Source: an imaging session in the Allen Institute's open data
# VIP interneurons surge when a rested mouse starts to run, and some upper ones also stir in long rest

VIP interneurons are usually described as the cells of visual cortex that switch on when a mouse runs. This mouse had no task to perform, and for an hour of flashed pictures it alternated between running and sitting still. Its VIP cells surged a few seconds into a run, then lost more than half their activity while the running went on. The longer the mouse had rested, the larger the surge.

Depth shaped what happened between surges. Most cells more than 200 µm below the surface stayed active through a run and fell quiet at rest. Many cells nearer the surface were quiet in sustained running, and some came to life after a minute of stillness, when the pupil was at its smallest. Even the well-known VIP response to a missing picture shifted between the two depths as the animal's state changed.

## The cells and the experiment

VIP cells are inhibitory neurons named for the vasoactive intestinal peptide they make. Other work shows that they mainly inhibit somatostatin interneurons, which in turn inhibit the dendrites of pyramidal cells. Active VIP cells can therefore release pyramidal cells from inhibition. Somatostatin cells inhibit VIP cells in return, so the two types compete. Running activates VIP cells, although its effect on the rest of the circuit depends on what the animal sees (Pakan et al., 2016, eLife; Dipoppa et al., 2018, Neuron).

The mouse was a seven-month-old male whose VIP cells made the calcium indicator GCaMP6f. Seven planes were imaged together about 11 times a second, four in primary visual cortex (V1) and three in the neighbouring lateromedial area (LM). Of 120 outlined objects, 84 were clearly brighter than their surroundings and are the cells described here, 46 in V1 and 38 in LM. Sixty "upper" cells lay at 71–160 µm, roughly layer 1 and the top of layer 2/3. Twenty-four "deep" cells lay at 217–274 µm, lower in layer 2/3.

The mouse had been trained to lick when a repeating picture changed. On this day the spout was withdrawn and it only watched. Eight photographs, its second set and already seen in six sessions, were flashed for a quarter of a second every three-quarters of a second. The picture changed 356 times and was left out 182 times. Five minutes of gray screen came before and after this hour, and a short film, repeated ten times, ended the session.

Activity is given as the percentage by which fluorescence exceeded a cell's quiet baseline, and differences as percentage points. All measurements come from this one session, and from the hour of pictures unless stated otherwise.

## Running brings a surge that fades

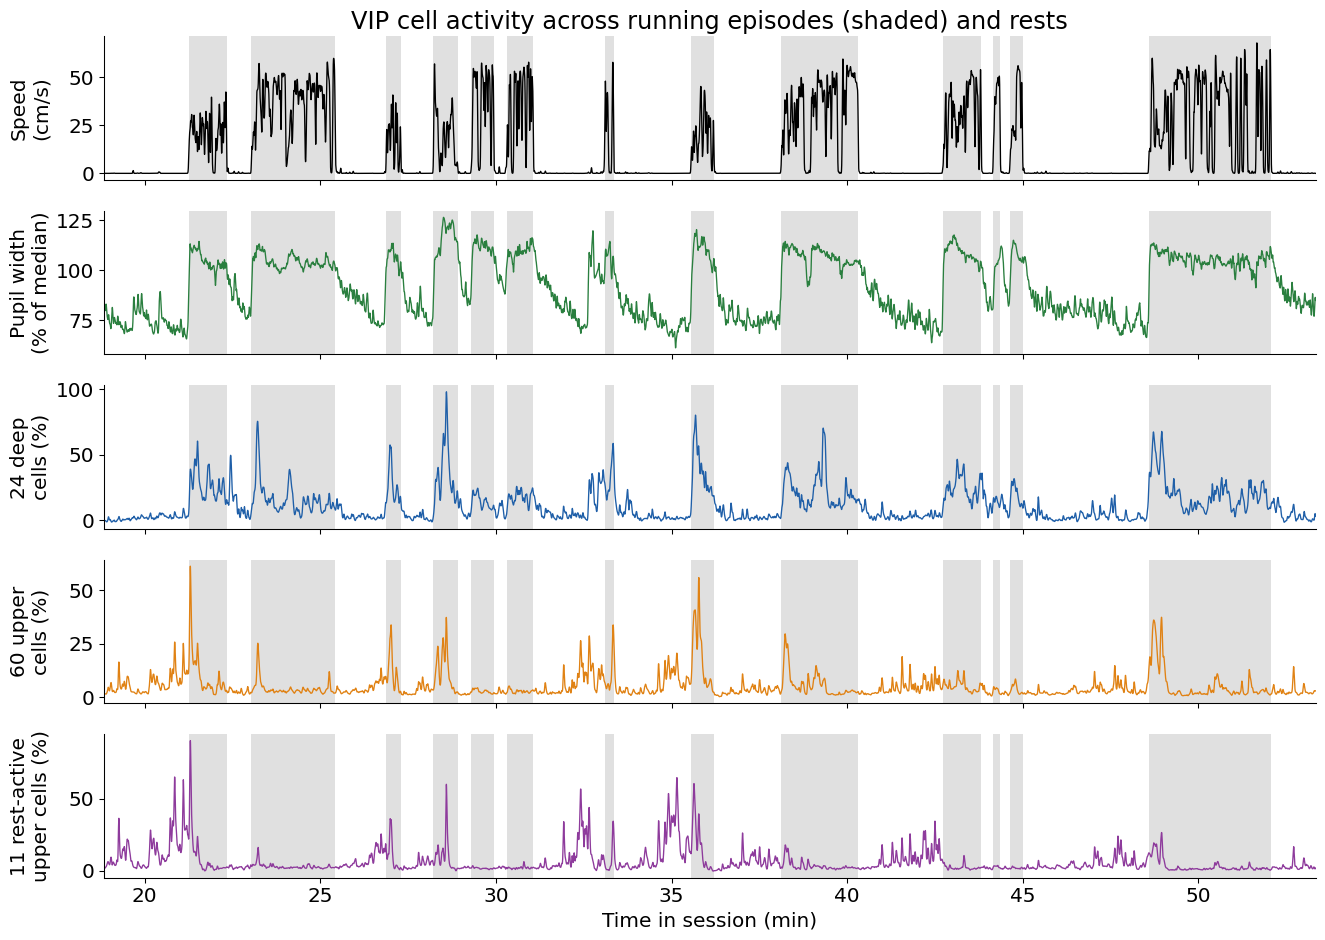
The figure shows about 35 minutes of the session. Over the whole hour of pictures, the mouse ran 42% of the time and began 24 running episodes, each after at least 15 seconds of rest. A typical episode lasted just under a minute. The pupil widened with every episode and shrank slowly afterwards.

A simple comparison of running with stillness gives the textbook answer: 63 of the 84 cells were significantly more active during running, and 10 were less active. But the response was far from steady. Mean activity was 3.1% in early rest, 10–45 seconds after a run had ended. It rose to 17.6% in early running, 2–20 seconds into an episode. In sustained running, from 45 seconds onward, it was down to 7.8%. Mean speed in those two phases was almost the same, 32 and 31 cm/s.

The fade was nearly universal. It appeared in 82 cells and was significant in 66, judged against records shifted in time. It occurred in 10 of the 12 episodes long enough to test. Its time constant was about 18 seconds, with a plausible range of 8 to 49. This is an average over irregular bursts, and about a third of the large ones came more than 20 seconds into a run. The fade persisted at matched speeds and with each of the eight pictures. The pupil narrowed slightly during a run, but at matched pupil width early activity was still 1.6 to 1.9 times later activity. Sideways movement of the brain explained almost none of the difference, and the glow of the surrounding tissue changed only about a tenth as much as the cells did.

Speed was thus a poor guide to these cells. It predicted 21% of the variation in population activity in held-out stretches of the session, and pupil width predicted 34%. Speed together with the recent history of running predicted 47%. Pupil width with its own history did as well, so the history that matters could be that of arousal.

Other work offers a possible mechanism. Noradrenergic axons in cortex are most active around the start of walking and then decline, whereas cholinergic axons stay active throughout (Reimer et al., 2016, Nature Communications). A passing noradrenergic drive on top of a steady cholinergic one would produce a surge followed by a plateau. Adaptation within the VIP cells could do the same. Neither transmitter was measured here.

## The longer the rest, the larger the surge

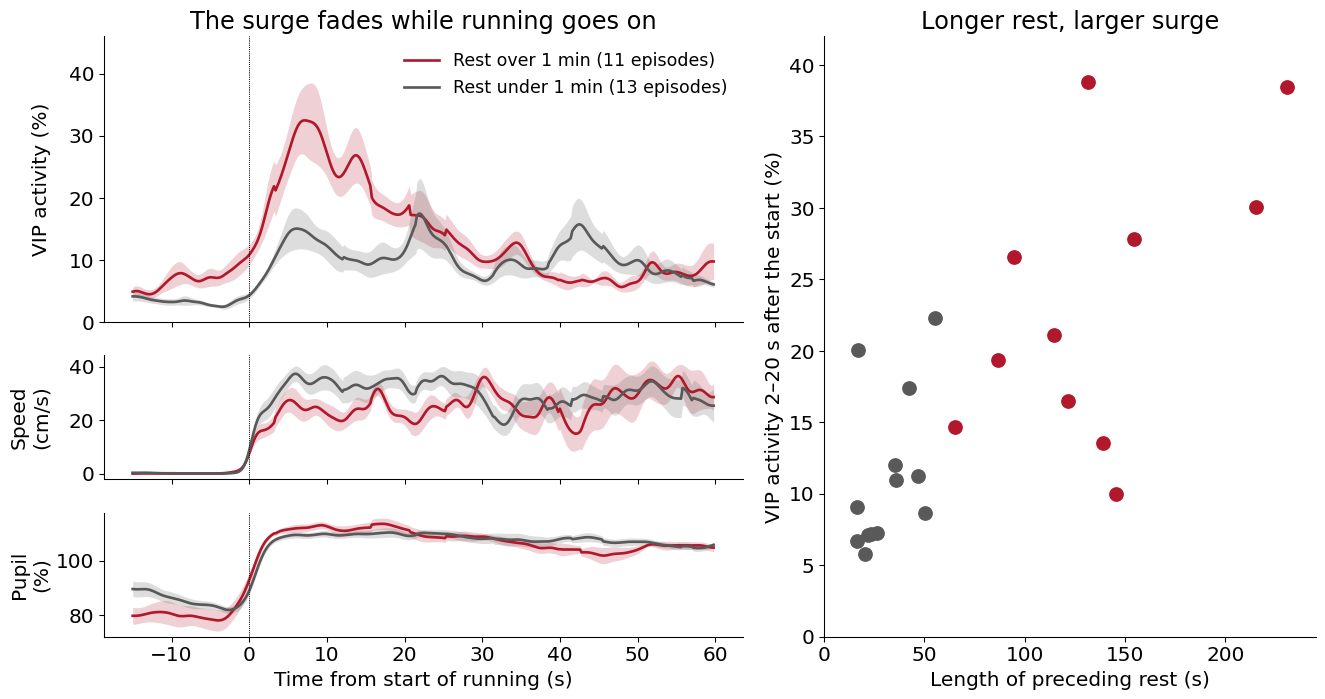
Rests lasted from 16 to 231 seconds, and their length predicted the next surge with a rank correlation of 0.72. After the 11 rests longer than a minute, activity in the early part of the episode averaged 23%. After the 13 shorter rests it averaged 11%. The relation held in both V1 (0.63) and LM (0.73), and in both upper and deep cells. Brief pauses restored little. When the mouse set off again after stopping for less than 15 seconds, activity rose by 3 points, against 12.5 at the start of a new episode.

The larger surges did not reflect harder running. The mouse actually ran more slowly after long rests, at 21 against 32 cm/s, and its pupil opened to about the same width. With speed, pupil width and time in the session accounted for, the correlation was still 0.50 (p = 0.02). Part of the effect was a head start, because activity was already higher at the end of long rests. Counting only the rise above that level gave a correlation of 0.52. There were also exceptions: one rest of nearly two and a half minutes was followed by only a weak surge.

Running may use up something that takes minutes of rest to replenish, such as releasable transmitter, the sensitivity of receptors or the excitability of the cells. Alternatively, a longer rest may leave the cortex drowsier, so that rousing it is a larger event. The pupil shrank furthest in the longest rests, and its smallest width predicted the surge just as well (−0.71). The session therefore cannot separate the two ideas, and both remain guesses.

## The surge follows the first steps

The VIP population gave no reliable warning of a run. In the last second and a half before the start, its activity was up by only 1.5 points, and was higher in just 13 of 24 episodes. Deep cells showed a hint of an earlier rise, as did the pupil, but neither reliably preceded the first small movements of the wheel.

Once the mouse moved, speed reached half its peak in 0.6 seconds and the pupil in 0.8 seconds. The VIP population needed 2.6 seconds, and peaked at about 6.5. The indicator cannot account for this delay, since the same cells followed individual flashes within a fraction of a second. Deep cells were recruited first, although they reached half their peak no sooner. In the first second and a half they rose by 7.8 points, while upper cells rose by only 1.5.

Rapid eye movements were also tied to running, at about six a minute compared with one or two at rest. The pupil widened after them, yet VIP activity did not change across 242 such movements (−0.1 ± 0.4 points). The surge looks like a slowly building consequence of arousal. It is too late to help launch a run and too slow to be a simple copy of the motor command.

## Deep cells follow running, while some upper cells prefer long rest

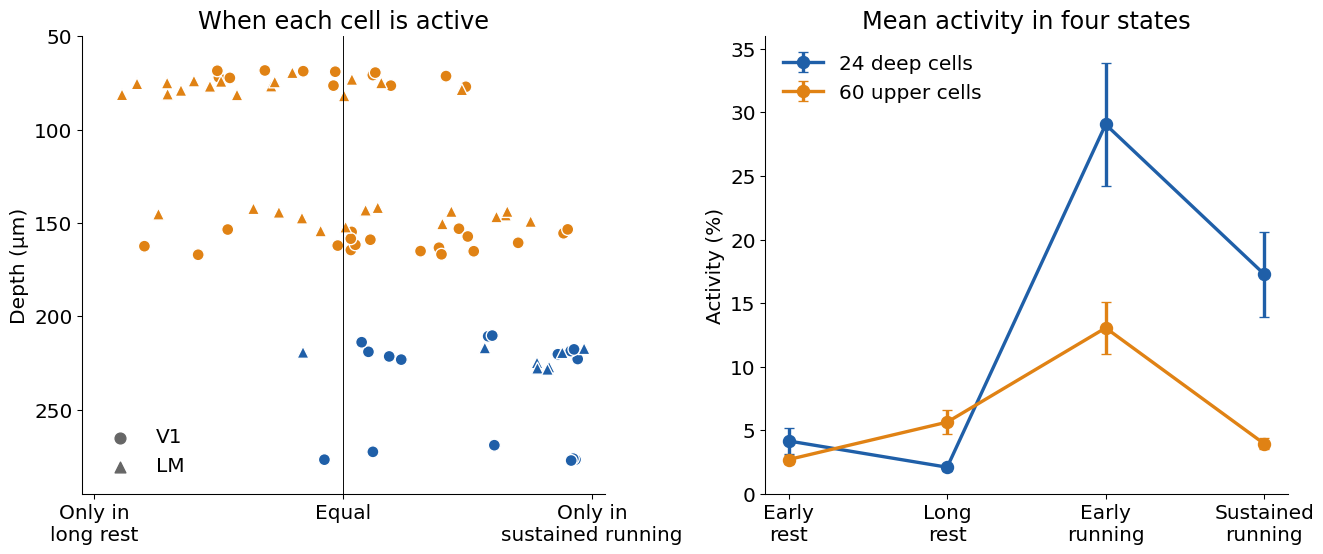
The clearest division among the cells appeared between sustained running and long rest. Long rest here means at least a minute without running, with the pupil below 80% of its median width. Deep cells averaged 17.3% in sustained running and 2.1% in long rest. Upper cells averaged 4.0% and 5.7%. Among the 24 deep cells, 16 significantly preferred sustained running and none preferred long rest. Among the 60 upper cells, 12 preferred running and 15 preferred rest.

The preference changed gradually with depth, with a rank correlation of 0.58 across cells and 0.93 across the seven planes (the figure spreads each plane's cells slightly in depth). The gradient appeared separately in V1 and LM. Each cell kept its place in the ranking from the first half of the session to the second (0.87). A shift of focus during running could brighten one plane and dim another, but the gradient was almost as strong when only brief calcium transients were counted (0.53).

Eleven cells, all of them upper cells and six from the top plane of LM, became clearly more active as a rest wore on. They form the bottom trace of the first figure. They averaged 3.8% in early rest, 12.3% in long rest and 3.2% in sustained running. This was not an accident of selection: cells picked in either half of the session showed a twofold to fivefold rise in the other half. Their activity also rose during rest in front of the blank gray screen. While the mouse sat still, these cells grew more active as the pupil shrank (correlation −0.46), whereas deep cells grew more active as it widened (+0.58). Yet the rest-active cells also joined the surge at the start of a run, so they were active at both extremes of arousal.

Different molecular types may underlie the gradient. In a study that identified V1 interneurons by their genes after imaging them, VIP cells were more active in running than in synchronized rest, with one exception. A reelin-expressing type, thought to correspond to layer 1 VIP cells, did the opposite (Bugeon et al., 2022, Nature). That study also linked state preference to the balance of excitatory and inhibitory acetylcholine receptors in each type. The rest-active cells here may be that reelin type, although their identity was not tested. If so, this session adds that they occur in LM too, and that their activity takes around a minute of stillness to emerge.

## The second picture set already acts as a familiar one

Novel pictures are known to excite VIP cells. Familiar pictures suppress them, and activity ramps up in the gaps between flashes (Garrett et al., 2020, eLife). After six earlier sessions, and with no reward on offer, this set produced the familiar pattern. Flashes significantly suppressed 59 cells and excited only two. A change of picture added a small response, averaging 1.5 points, in 12 cells.

When a picture was left out, 76 of the 84 cells increased their activity and none decreased it. The population climbed for 0.8 seconds, until the next picture cut it off. This climb was about six times the ordinary swing between flashes. Omissions produced no significant widening of the pupil over the following seconds.

The ramp need not mean that the cells noticed something missing. On average it began before the picture was due and simply continued. Electrical recordings in the same task likewise show firing in visual cortex rising without interruption through an omission (Nitzan and Buzsáki, 2025, Science Advances). The simplest reading is that each picture recruits inhibition, plausibly from somatostatin cells, and that VIP cells recover for as long as the screen stays gray.

## The animal's state shifts which cells respond most to a missing picture

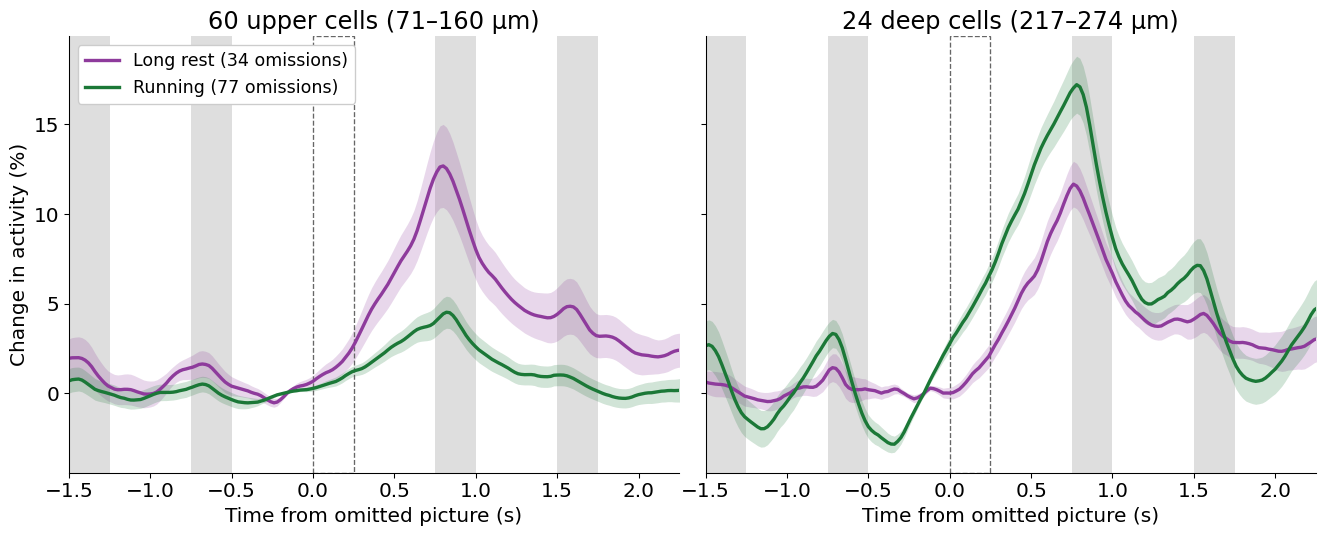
In the figure, gray bars mark pictures and the dashed box marks the missing one. The omission response of the whole population did not differ significantly between long rest and running, at 9.0 and 6.7 points. That similarity concealed a difference between the two depths.

Upper cells responded with 9.2 points in long rest and only 3.6 during running. Deep cells responded with 8.7 points in long rest and 14.5 during running. Forty-three of the 60 upper cells gave their larger response in long rest, compared with 7 of the 24 deep cells. The shift in balance between depths held when each rest or running episode counted as a single observation (p = 0.0003), although the change in upper cells alone was then borderline. Across 97 omissions during rest, upper cells responded more strongly the smaller the pupil was (rank correlation −0.36).

The deep cells' gain in running is less secure. The glow around them, presumably from fine VIP processes, responded more in long rest, like the upper cells, and the gain was significant only once that glow was subtracted. It vanished when the dim objects in those planes were counted too (9.3 points in long rest, 9.8 in running). Any preference for running thus belongs to the bright deep cell bodies and not to all VIP tissue at that depth.

A strong omission response is no proof of an alert animal. Upper cells gave a large one when this mouse appeared least aroused. A likely explanation is that the gap between pictures lifts inhibition from all VIP cells, and the ones that fire are those the current state has brought closest to threshold.

## Pictures lower VIP activity in both running and rest

Running in front of the gray screen gave a mean activity of 20%. Running at the same average speed during the flashes gave 11%, and 70 of the 84 cells were lower. The flashes happened to begin in the middle of a run, and activity fell from 33% to 8% although the pupil stayed wide and the mouse kept going, at about half the speed. This fits the finding that strong visual contrast suppresses VIP cells (Millman et al., 2020, eLife).

Resting activity fell as far, from 15% in three rests on gray to 4% during the flashes, so on average running added about as much on either screen. Even the deep cells averaged about 20% at rest on gray. Their quietness at rest thus seems to depend on the pictures. During the flashes, V1 and LM rose and fell largely together (correlation 0.73).

The film held resting activity low at every depth, at 3% overall. During running, the typical cell at 71–75 µm kept only 36% of its activity on the preceding gray screen, against 85% at 148–160 µm and 92% for deep cells. The shallowest cells kept the least against either of that screen's two runs, but the amounts are unreliable: deep cells reached 60% of one and 140% of the other. The shallowest cells may have the least running-related excitation to set against inhibition driven by the scene.

The screen may also shape the fade. Both runs on the closing gray screen showed a decline, but neither long run on the opening one did, and in one activity rose from 25% to 36% over the first minute. The fade is therefore established only for running during flashed pictures.

## What this suggests about the circuit

In this mouse, two moments with the same speed, the same pupil and the same picture could find the VIP population at quite different levels, depending on the previous few minutes. If these cells release pyramidal neurons from inhibition as other work indicates, that release should be strongest in the first 20 seconds or so after a long rest ends. Deep VIP cells would then carry it through the run, and some upper cells would supply it during long rest. Pyramidal and somatostatin cells were not recorded, so these are predictions. They rest on 24 running episodes and seven planes in one animal, with the pupil as the only sign of how drowsy it became.

